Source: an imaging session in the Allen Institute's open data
# Two ways of seeing near the border of layers 4 and 5 in mouse visual cortex

A visual stimulus might be expected to make visual cortex more active. In this mouse that depended on what its legs were doing. While it stood still, the excitatory cells in the middle of its primary visual cortex produced about as much activity in front of pictures, spots or drifting stripes as in front of an empty grey screen. Stimuli changed which cells fired but hardly changed the total. A screen full of stripes tended to lower it, and set the tissue oscillating at four cycles a second.

When the mouse ran, the same cells became quieter on grey and about twice as active under stimulation. Under flashed stimuli the change was a step. It was under way as the wheel began to turn and was gone about a second after the wheel stopped. This animal alternated between sprinting and standing some 200 times in an hour, so both modes can be seen under every stimulus.

## The circuit and the experiment

Layer 4 of the primary visual cortex is the main recipient of signals relayed from the eye by the thalamus. Its small excitatory cells pass them to the rest of the cortical column. Just beneath lie the larger pyramidal cells of layer 5, which gather input from across the column and send results to other brain areas. Both layers are held in check by local inhibitory cells, and both receive chemical signals that report movement and arousal.

This session from the Allen Institute's V1 Deep Dive project followed excitatory cells in one 102-day-old male mouse. The cells made the calcium indicator GCaMP6s, which brightens when they fire. Six planes, 338 to 418 µm deep, were each imaged six times a second. Many cells showed up in several planes, and the 2,655 detected outlines came down to 1,424 distinct cells. Cell bodies grew markedly across a tilted boundary within the volume, which I take to be the border between layers 4 and 5.

The mouse was head-fixed on a wheel and had no task. In separate blocks it saw drifting gratings, either full-screen or in a 30° patch. It also saw bright and dark spots and natural pictures, both flashed about three times a second, a repeated 30-second movie, and five minutes of grey. It ran for 34% of the time, at 37 cm/s on average, in bouts that typically lasted five seconds.

The cells had the usual visual properties. Full-screen gratings revealed tuning in 40% of them, 40% distinguished among 118 pictures, and 65% had a receptive field, a small region of the screen where spots drove them. At least 76% followed the movie. Their movie responses agreed as well across half an hour as between alternating repeats (correlations of 0.53 and 0.54).

"Activity" below means the summed size of calcium events, an indirect measure of firing that favours bursts over single spikes. Cell signals are contaminated by the neuropil, the surrounding mesh of axons and dendrites. Where a stricter removal of that signal matters, I give both values.

## Running quiets the cells on grey and doubles their activity under stimulation

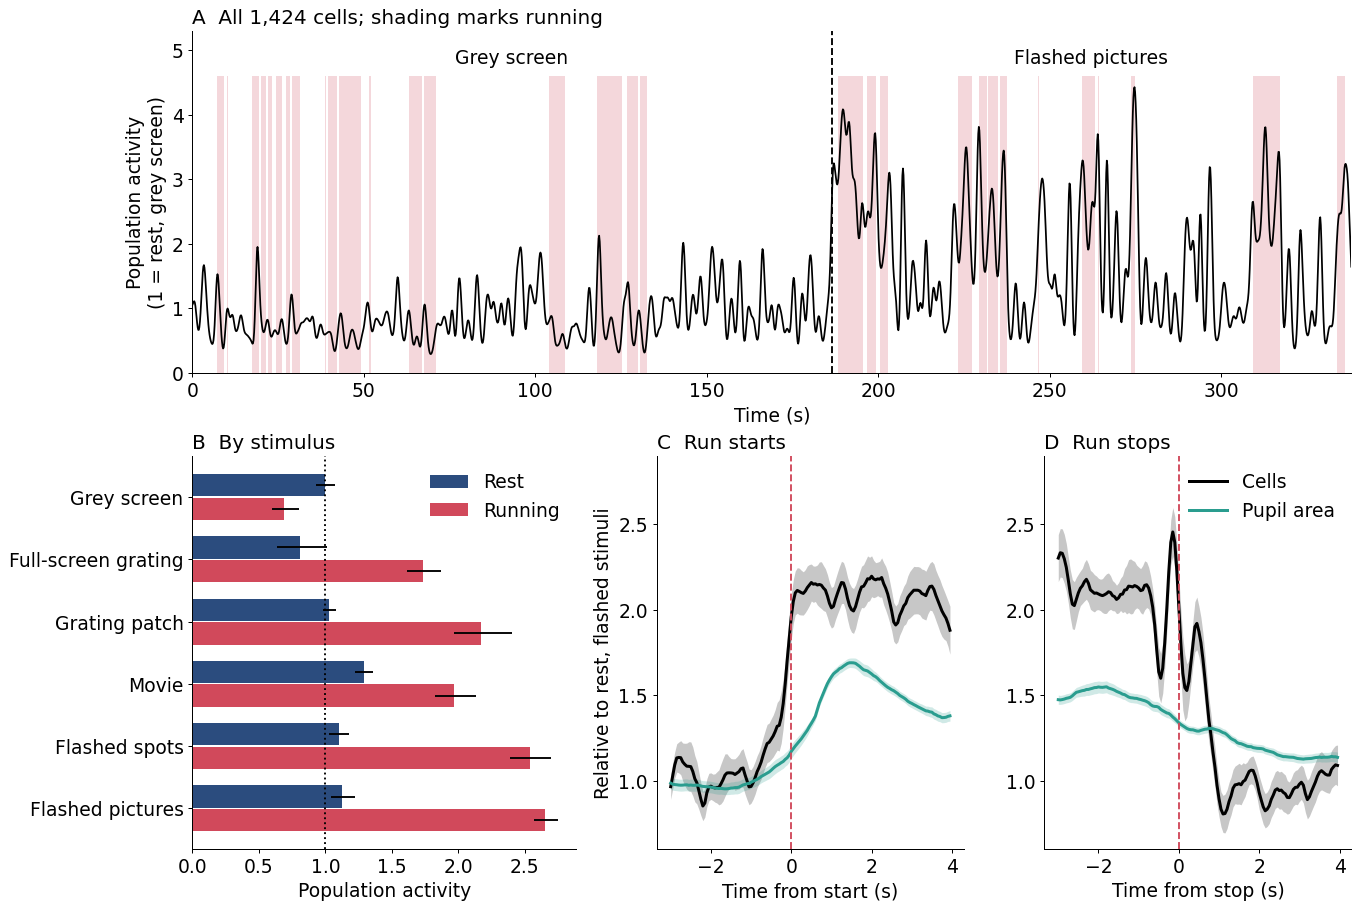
On the grey screen, running lowered population activity to 0.69 of its resting level (95% interval 0.59 to 0.82). During flashed spots and pictures, running raised it 2.3-fold (2.2 to 2.4). The factor was 2.1 for both kinds of grating and only 1.5 for the movie. Panel A shows the reversal as pictures replace grey, and panel B compares all the stimuli.

The increase was nearly universal. Under flashed stimuli, 84% of cells were reliably more active during running and 0.2% were less active. On grey, 18% were reliably suppressed and 3% enhanced, against a chance level of 2.5% each. The cells that were busiest at rest lost most. The most active tenth, picked in one half of the grey period and measured in the other, fell by 54% during running, while the remainder fell by 24%. Yet the cells busiest on grey gained 2.5-fold from running when stimuli were flashing. So the two effects occur in the same cells.

Brain movement is an unlikely cause, since it should not reverse with the contents of the screen. Stricter neuropil removal left the reversal intact, at 0.58 and 2.2. The increase appeared in spot sequences both before and after the grey period. The suppression is the less secure half, because it rests on 11 running bouts.

Amplification of visual responses by running is well known (Niell and Stryker, 2010). Its effect without a stimulus varies between studies: Pakan and colleagues (2016) found little in darkness, and Ayaz and colleagues (2013) found increased spontaneous firing. Intracellular recordings suggest how both signs could arise together. During running, the membrane voltage of cortical cells becomes steadier and sits closer to the firing threshold (Bennett and colleagues, 2013; Polack and colleagues, 2013). A steadier cell crosses threshold less often by accident and more readily when real input arrives. That would fit these cells, although their voltage was not measured.

## The change is a step that arrives with the first stride

Across 38 starts during flashed stimuli, the population was halfway to its running level about 0.15 s before the wheel began to turn (panel C above). That lead is only one imaging frame, and some measures of activity cannot tell it from zero. The pupil, moved by slow muscles, reached half its dilation about half a second after the cells. Across 40 stops, activity was halfway down about 0.6 s after the wheel halted (panel D). At one second the cells were back at their resting level, while the pupil was still 29% larger than its resting average. The sharp wobble at the moment of stopping may be tissue movement.

Speed hardly mattered. Activity was 2.3 times the resting level at 2 to 10 cm/s and 2.2 times above 50 cm/s, although the slow speeds came largely from the edges of fast bouts. Pupil size did not explain the change either. In the resting mouse, activity stayed within several percent of its average across a 1.8-fold range of pupil area. At closely matched pupil sizes, running still multiplied activity by 2.5.

Rapid eye movements were a partial exception. At rest they came with a 1.6-fold rise in activity, so the wheel does not capture everything that excites these cells. But running had its full effect, 2.4-fold, at moments more than a second from any such eye movement.

A change that starts so early and ignores speed probably comes from inside the brain, along with the command to move, although whisking and shifts of posture were not measured. Fast release of acetylcholine, or a shift in the state of the thalamus, could act this quickly. The recording cannot choose between them.

## At rest, a grating redistributes activity and adds little to it

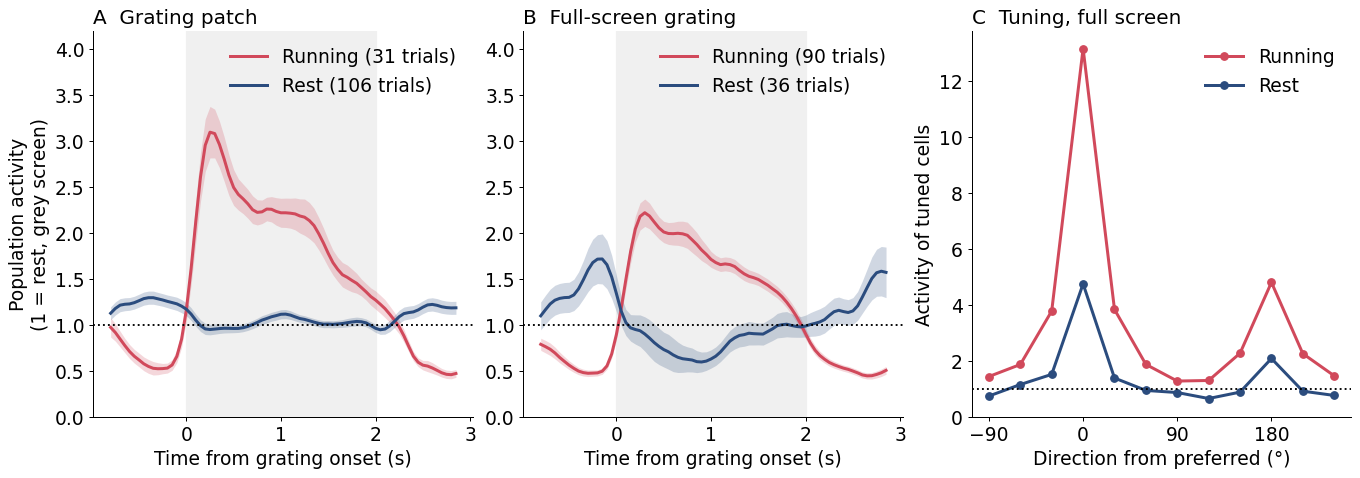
Each grating lasted two seconds, with one second of grey between gratings. In the running mouse, the patch raised activity to 3.8 times its level in the preceding gap, and the full screen raised it to 3.4 times. In the resting mouse the corresponding figures were 0.81 and 0.53. The population was more active between gratings than during them.

Part of this inversion is a rebound in the gaps. Compared with the long grey period, resting activity was 1.03 during the patch and about 0.8 during the full screen. A stricter measure of activity, with more neuropil removed, softened the contrasts with the gaps, to just under twofold when running and to 0.91 and 0.75 at rest. For the patch, the inversion had gone by the second half of the session. The firm result is that gratings added little or nothing to the resting total. Other stimuli added modest amounts: 10% for spots, 13% for pictures and 29% for the movie.

Individual cells still saw the gratings. At rest, tuned cells answered their preferred full-screen grating with 4.8 times their grey-screen activity, and most other directions left them near or below that baseline (panel C). Running lifted the peak to 13 times and kept the shape of the curve. At rest, then, the gains of the few cells that a grating suited were offset by small losses among the many.

Large gratings were less effective than small ones. The 526 layer 4 cells in the part of the field best driven by the patch were only about half as active for the full screen as for the patch. This is surround suppression, in which stimulation outside a receptive field dampens the response. The ratio was 0.55 at rest and 0.53 during running. Ayaz and colleagues found that running weakens surround suppression, but these cells showed no such relief at the two sizes tested.

One possible mechanism for the steady resting total is inhibition that grows in step with excitation and is shared across the neighbourhood. Running would tip that balance towards excitation while leaving its dependence on stimulus size alone.

## Full-screen gratings set the resting tissue oscillating at four cycles a second

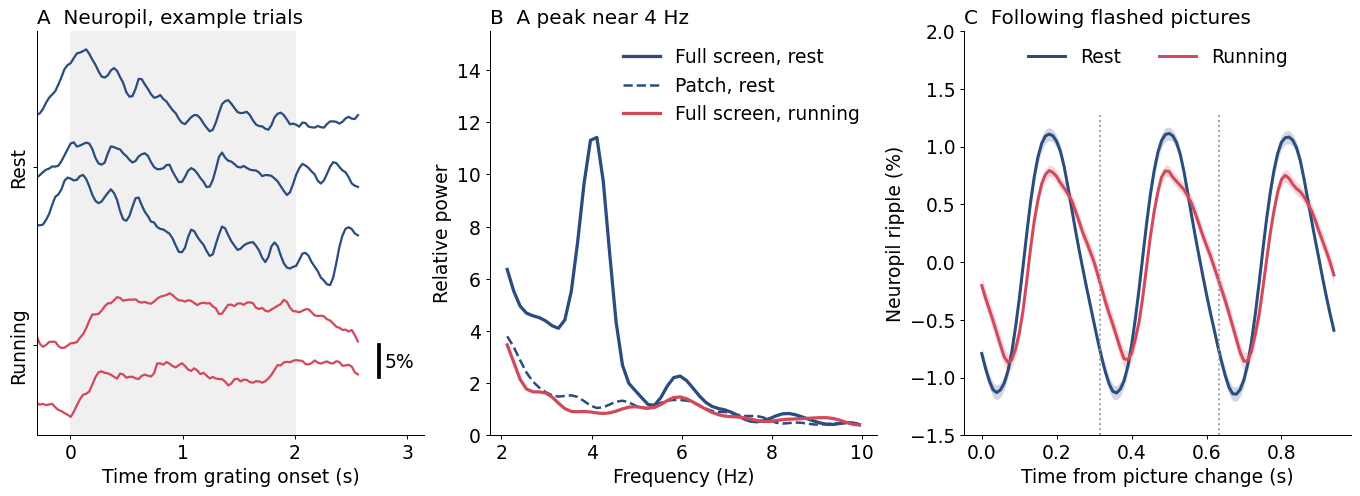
The six planes were scanned in turn, so together they sampled the shared neuropil signal 36 times a second. This exposed a rhythm too fast for any single plane. When a full-screen grating appeared before the resting mouse, the neuropil rose and fell in waves, with crests about 0.11, 0.39 and 0.63 s after onset. Panel A shows three of the strongest resting trials and two typical running trials.

The rhythm peaked at 4.1 Hz (panel B; the bump at 6 Hz is the scanning rate). Power between 3 and 5 Hz was 4.4 times greater on the median resting trial than on the median running trial. In 22 of 36 resting trials it exceeded the level reached by only one running trial in twenty. The difference appeared both early and late in the session. Rest alone was not enough: the patch gave a ratio of just 1.1, and neither grey nor the movie produced such a peak.

The stronger the rhythm, the quieter the cells: across resting trials, the rank correlation between the two was −0.68. The resting tissue also followed rhythmic stimuli more strongly. Spots and pictures changed at 3.2 Hz, and the neuropil ripple at that rate was 1.5 to 1.9 times larger at rest than during running (panel C), even though the cells were less than half as active.

The grating rhythm resembles a known 3 to 5 Hz oscillation of mouse visual cortex. Visual stimuli can trigger it, and it makes cells less responsive (Einstein and colleagues, 2017). It has been tied to the loop between thalamus and cortex (Nestvogel and McCormick, 2022). My guess is that a large stimulus pushes the resting loop into alternating bursts and silences, and that the silences remove more firing than the bursts supply.

The identification is uncertain. The rhythm was visible in the neuropil but not in cell bodies once the neuropil was subtracted, so it may lie mostly in axons and dendrites. Its frequency is also close to four times the grating's 1 Hz drift rate, and no other rate was tested. Neither the eye nor the wheel showed a matching rhythm.

## Running makes pictures easier to tell apart and reduces the noise in their responses that cells share

The extra activity carried information. With equal numbers of examples from each state, the population's pattern on a new trial identified which of 12 pictures, always shown in the same order, was on the screen 86% of the time during running and 42% at rest. For 99 pictures, each learned from a single example, the scores were 32% and 9%, against a chance level of 1%. The movie again gained less: among 81 moments, the correct one was identified 59% of the time during running and 43% at rest.

Cells also fluctuate together from trial to trial, and running's effect on this shared noise depended on the stimulus. During pictures, the average correlation between two cells fell about fivefold, from 0.05 at rest to 0.01 during running. During the movie it stayed near 0.02. Much of the sharing involved the neuropil. Stricter removal, which also discards some real common activity, left 0.003 or less throughout, though running still roughly halved the value for pictures.

Shared noise was not the main obstacle at rest. Scrambling it away raised the resting score for 12 pictures by only 5 to 10 points, far short of the running score. Running seems to help mainly by lifting each cell's response above its own background. Some of the measured benefit may be optical, because larger calcium signals are easier to detect.

During the movie, sharing followed function more than position. Under the stricter measure, pairs with closely similar responses correlated at 0.020 to 0.025, about seven times the average. Close neighbours correlated only about twice as strongly as cells roughly 300 µm apart. Cells that like the same things probably receive common input.

## Layer 5 cells answer pictures more dependably and are less suppressed at rest

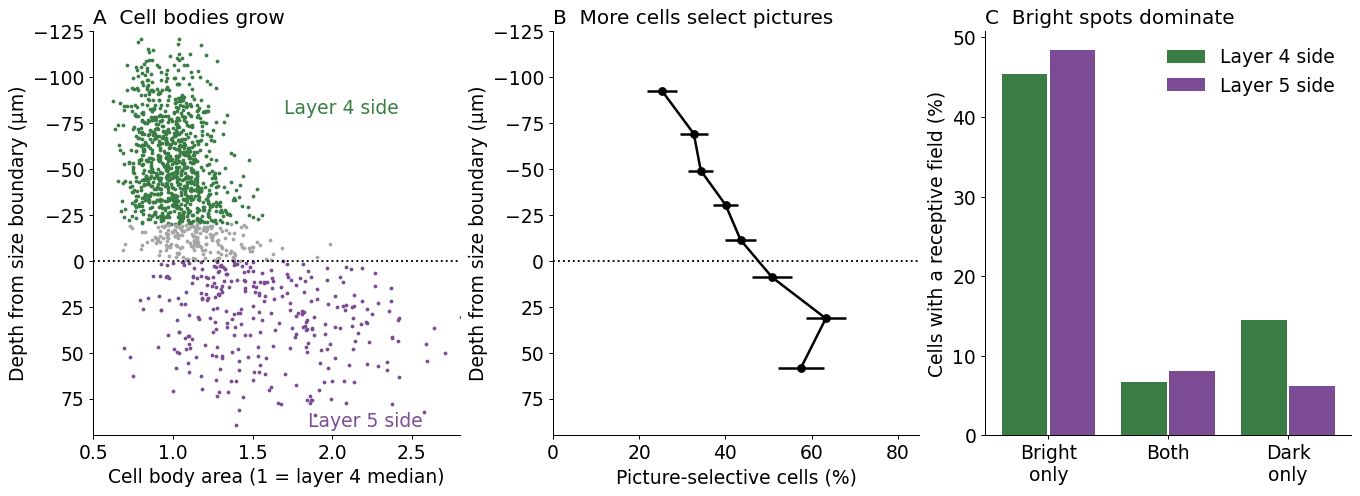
The 310 cells below the size boundary had cell bodies 1.5 times larger in area than the 928 cells well above it (panel A). Signal quality was similar in the two groups. Both took part in the running switch, gaining 2.3-fold in layer 4 and 2.7-fold in layer 5 under flashed stimuli.

The share of cells that reliably distinguished the 118 pictures rose with depth, from 34% on the layer 4 side to 57% on the layer 5 side (panel B). Because the border was tilted, the two groups also lay in different parts of the visual map. In a strip where they overlapped, the difference held, at 32% against 61%. With 12 pictures repeated 40 times each, the gap nearly closed, at 48% against 52%. Layer 4 cells may thus be just as selective but need more repeats to show it.

The resting suppression by full-screen gratings was strongest in layer 4. Its activity fell to 0.37 of the level in the gaps, while layer 5 stayed at 1.1. Position accounts for part of this. In the overlapping strip the values were 0.43 and 0.88, and relative to the long grey period both layers dipped there, to about 0.75 and 0.85.

Layer 5 pyramidal cells pool inputs from many cells and several layers. Such pooling could give them steadier responses to complex scenes and keep them more active when layer 4 is held down.

## Bright spots drive more cells than dark spots

Of 924 cells with a receptive field, 651 responded reliably only to bright spots, 175 only to dark spots and 98 to both. The two kinds of spot appeared equally often. Depending on how responses were scored, the bias was two or three to one in layer 4 and four to eight to one in layer 5 (panel C above shows the higher estimates). Stricter neuropil removal reduced it to two to one overall, with 371 bright-only and 182 dark-only cells, and layer 5 remained the more lopsided. Bright spots were more effective in both behavioural states and in both spot sequences.

This is the reverse of a survey by Tring and colleagues (2022), mostly of the shallower layers 2 and 3, in which 55% of cells responded only to dark and 27% only to bright. They also found that the two types cluster into domains. Here clustering was weak at most: the share of dark-only cells among the close neighbours of other dark-only cells exceeded chance by only one to five percentage points.

Thalamic inputs signalling light increments may simply outnumber the others at this depth and at this place in the visual map. One site cannot separate a property of the layers from a local accident. The result also relies on the recorded labels for bright and dark, which I could not confirm independently.

## What this session suggests

In this one mouse, the cells where visual signals enter the cortex kept their stimulus preferences while moving between two operating modes every few seconds. At rest their total activity changed little from one stimulus to another, and full-screen gratings drew the surrounding tissue into a slow rhythm. During running their background firing dropped, the rhythm faded, and the total began to report whether there was something to see.

The mouse chose when to run, so these are associations, and inhibitory cells and thalamus went unrecorded. The screen also seemed to influence that choice: the animal ran 59% of the time during full-screen gratings and 26% during patches.

